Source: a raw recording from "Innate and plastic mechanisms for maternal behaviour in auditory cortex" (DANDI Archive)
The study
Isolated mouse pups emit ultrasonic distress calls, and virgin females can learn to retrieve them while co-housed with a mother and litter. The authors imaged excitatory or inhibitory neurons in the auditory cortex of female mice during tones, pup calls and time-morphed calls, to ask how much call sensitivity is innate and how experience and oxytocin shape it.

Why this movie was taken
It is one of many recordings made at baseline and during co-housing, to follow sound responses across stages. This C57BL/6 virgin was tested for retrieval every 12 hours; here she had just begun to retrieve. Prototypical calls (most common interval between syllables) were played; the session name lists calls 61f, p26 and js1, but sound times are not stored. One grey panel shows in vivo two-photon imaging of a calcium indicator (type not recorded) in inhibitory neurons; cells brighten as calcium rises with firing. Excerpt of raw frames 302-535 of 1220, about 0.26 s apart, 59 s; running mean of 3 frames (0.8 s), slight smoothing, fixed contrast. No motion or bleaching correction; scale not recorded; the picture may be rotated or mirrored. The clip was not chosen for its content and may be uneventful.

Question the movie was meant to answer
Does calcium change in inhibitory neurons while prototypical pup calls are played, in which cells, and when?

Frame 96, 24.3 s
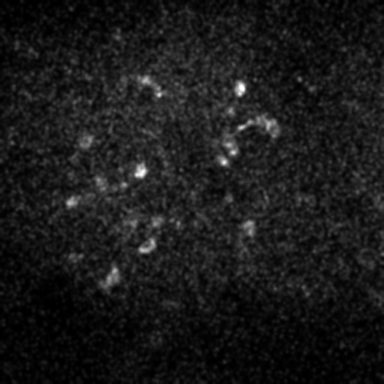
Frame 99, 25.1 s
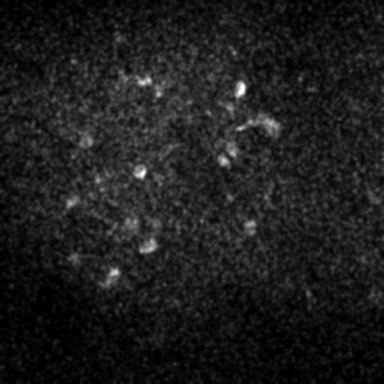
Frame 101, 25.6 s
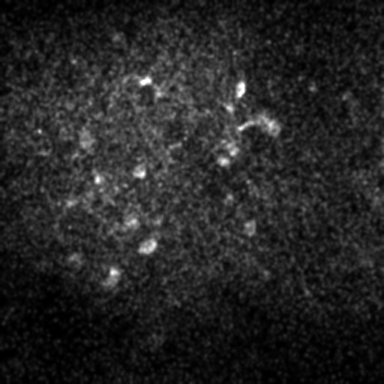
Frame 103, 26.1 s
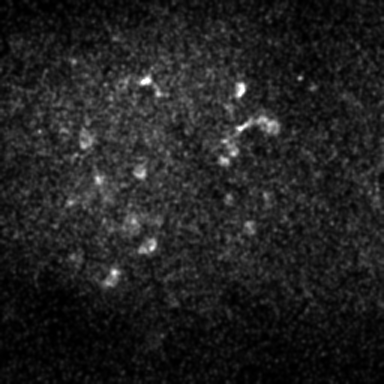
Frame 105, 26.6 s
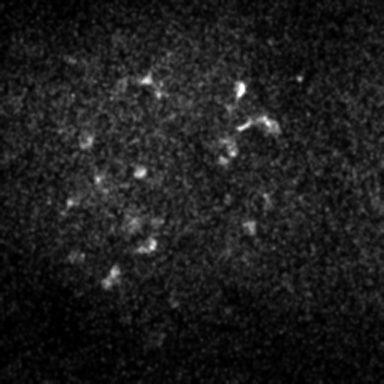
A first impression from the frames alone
Largest regional brightening: neuropil fades before some cell bodies, dendrite peaks later. Seen: haze rises steeply from 25.1 to 25.6 s, much more on the left than the right, and is mostly gone by 26.6 s. The left row soma and the small body about double, and the dendrite is still gaining at 26.1 s, while the soma left of centre and the middle row soma do not rise. Established: fine processes can clear calcium faster than somata. Inference: shared input to a patch of interneurons, or arousal, fits the regional pattern and staggered decay better than one movement in and out of focus, though the wedge-shaped cell also reshapes.

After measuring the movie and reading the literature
Brief calcium glow among inhibitory neurons, mostly one side
For about a second, the mesh of fine fibres between inhibitory neurons brightened by half or more on one side of the picture, with only 6 or 7 of 21 measured cell bodies and processes rising beyond it, and weaker events of the same kind appear in all five other recordings opened.

The movie shows inhibitory neurons of auditory cortex in a virgin mouse that had just begun to retrieve pups. Around 25-26 s the mesh of unresolved fibres between the cells lights up. No calcium-insensitive channel, z-stack, sound times or movement record exists, so neither its cause nor a complete exclusion of focus change is possible.

The rise itself is secure. The upper left gains 68%, about 19 noise SDs, against 20-26% on the right. It falls off smoothly from left to right and peaks nearly everywhere within one frame. It lasts longer than the three-frame mean and survives its removal, climbing over about 1.3 s and falling in about 0.5 s, so averaging did not make it, though averaging blurs fine timing.

Of 21 measured bodies and processes, 6 or 7 rise beyond the haze, depending on how much surround is subtracted; 6 do not brighten at all, including the soma left of centre and the middle-row soma. Such mixed behaviour speaks against a laser or gain change. The image shifts by only 0.2 px, and the increment scales with local brightness. Against a purely calcium reading, fine structure during the event departs from the clip median more than at 95% of times, which extra activity or a focus change could both cause, and an earlier similarity test proved too insensitive to blur. I put real calcium at about 75% and focus at 19%.

Two parts of the first reading fail. None of 10 structures is shown to outlast the haze, and the dendrite, already bright for seconds, lags the haze by anything from -1 to +5 frames over 4 events.

The event is not special to this stage or to calls. All 5 other movies, including this field at naive baseline and a mouse hearing tones, have neuropil events of at least 1.25x, 24 in all; at 18 of them the image also moves, which suggests movement or arousal there but does not show it here. In the two sessions of this one field a left-right gradient recurs as the second mode of variation, but correlation declines evenly with distance and no boundary appears, so separate patches are not supported. The same cells did not recur in 10 other events, and no common sound period was found.

The nearest paper opened is PMC6338468, where interneuron neuropil bursts precede and outpace somata; PMC5519560 reports distance-graded neuropil coherence in V1. The source paper could not be opened; the record mentions only cell tuning. What is left as new is one large example in another cell class and area.

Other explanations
1. Focus (z) movement or tilt: ~19%. For: the drop in similarity to the clip median, dip before, rise in dark tissue, slowly reshaping wedge cell, image shifts at 18 of 24 events in other movies. Against: only 0.2 px lateral shift here, cells going both ways under a uniformly rising haze, smooth 1-1.3 s course. Not excluded.
2. Laser or detector gain: <2%; regional gradient, 6 of 21 structures not rising.
3. Flat stray light: <3%; increment scales with baseline.
4. Photon noise or bleaching: <1%.
5. Display, averaging or excerpting: cannot create it. It spans more than 6 frames against a 3-frame mean, survives deconvolution, and contrast is fixed. Averaging does blur timing by about 0.8 s, so onset order and lags of 1-2 frames are weak. One 59 s excerpt of a 312 s recording limits event counts.
6. Cause, within real calcium: pup call, arousal/movement or spontaneous. All open. No common period over five movies with pup calls (permutation p 0.47), a weak test; 9-10 s autocorrelation bumps are only suggestive. The image shifts at many events elsewhere favour movement or arousal there, not shown here.

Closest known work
Nearest: PMC6338468 (opened by passages), GCaMP6s in striatal cholinergic interneurons. Same: bursts in a neuropil made by the labelled cells' own arbors, distinct from individual somata; there neuropil precedes somata and decays faster (2.32 against 4.35 s), which is not resolved here. Differs: striatum, one-photon endoscope, synchronous over the whole field, not graded.
PMC5519560 (opened by passages): two-photon neuropil in mouse V1; coherent fluctuations whose correlation falls gently with distance and depends on brain state. Differs: V1, not restricted to interneurons.
PMC9950142 (abstract only): two-photon neuropil follows the LFP.
PMC6428725 (abstract only): CA1 interneuron dendrites during locomotion.
PMC8387235 (opened by passages): auditory-cortex photometry in co-housed virgins; no neuropil maps in the passages read.
Left as new: only the setting (inhibitory-cell neuropil in auditory cortex) and one large graded event.

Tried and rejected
Lateral motion as the cause: 0.2 px. Travelling onset: none seen at this frame rate. Discrete patches: no border. Recurring cell set: 0 of 10 other events above r 0.35. Exact recurrence of the map: r 0.80 with baseline frame 103 came from hand-picked smoothed maps; an unbiased scan gave at most 0.66 in windows with a mean rise of only 5%. Common ~10 s sound period: not significant. Staggered decay: not resolved. Suppression of the soma left of centre: lowest 3.6% of windows, and significant only with full surround subtraction. Frame-to-frame similarity as a focus test: too insensitive to blur.

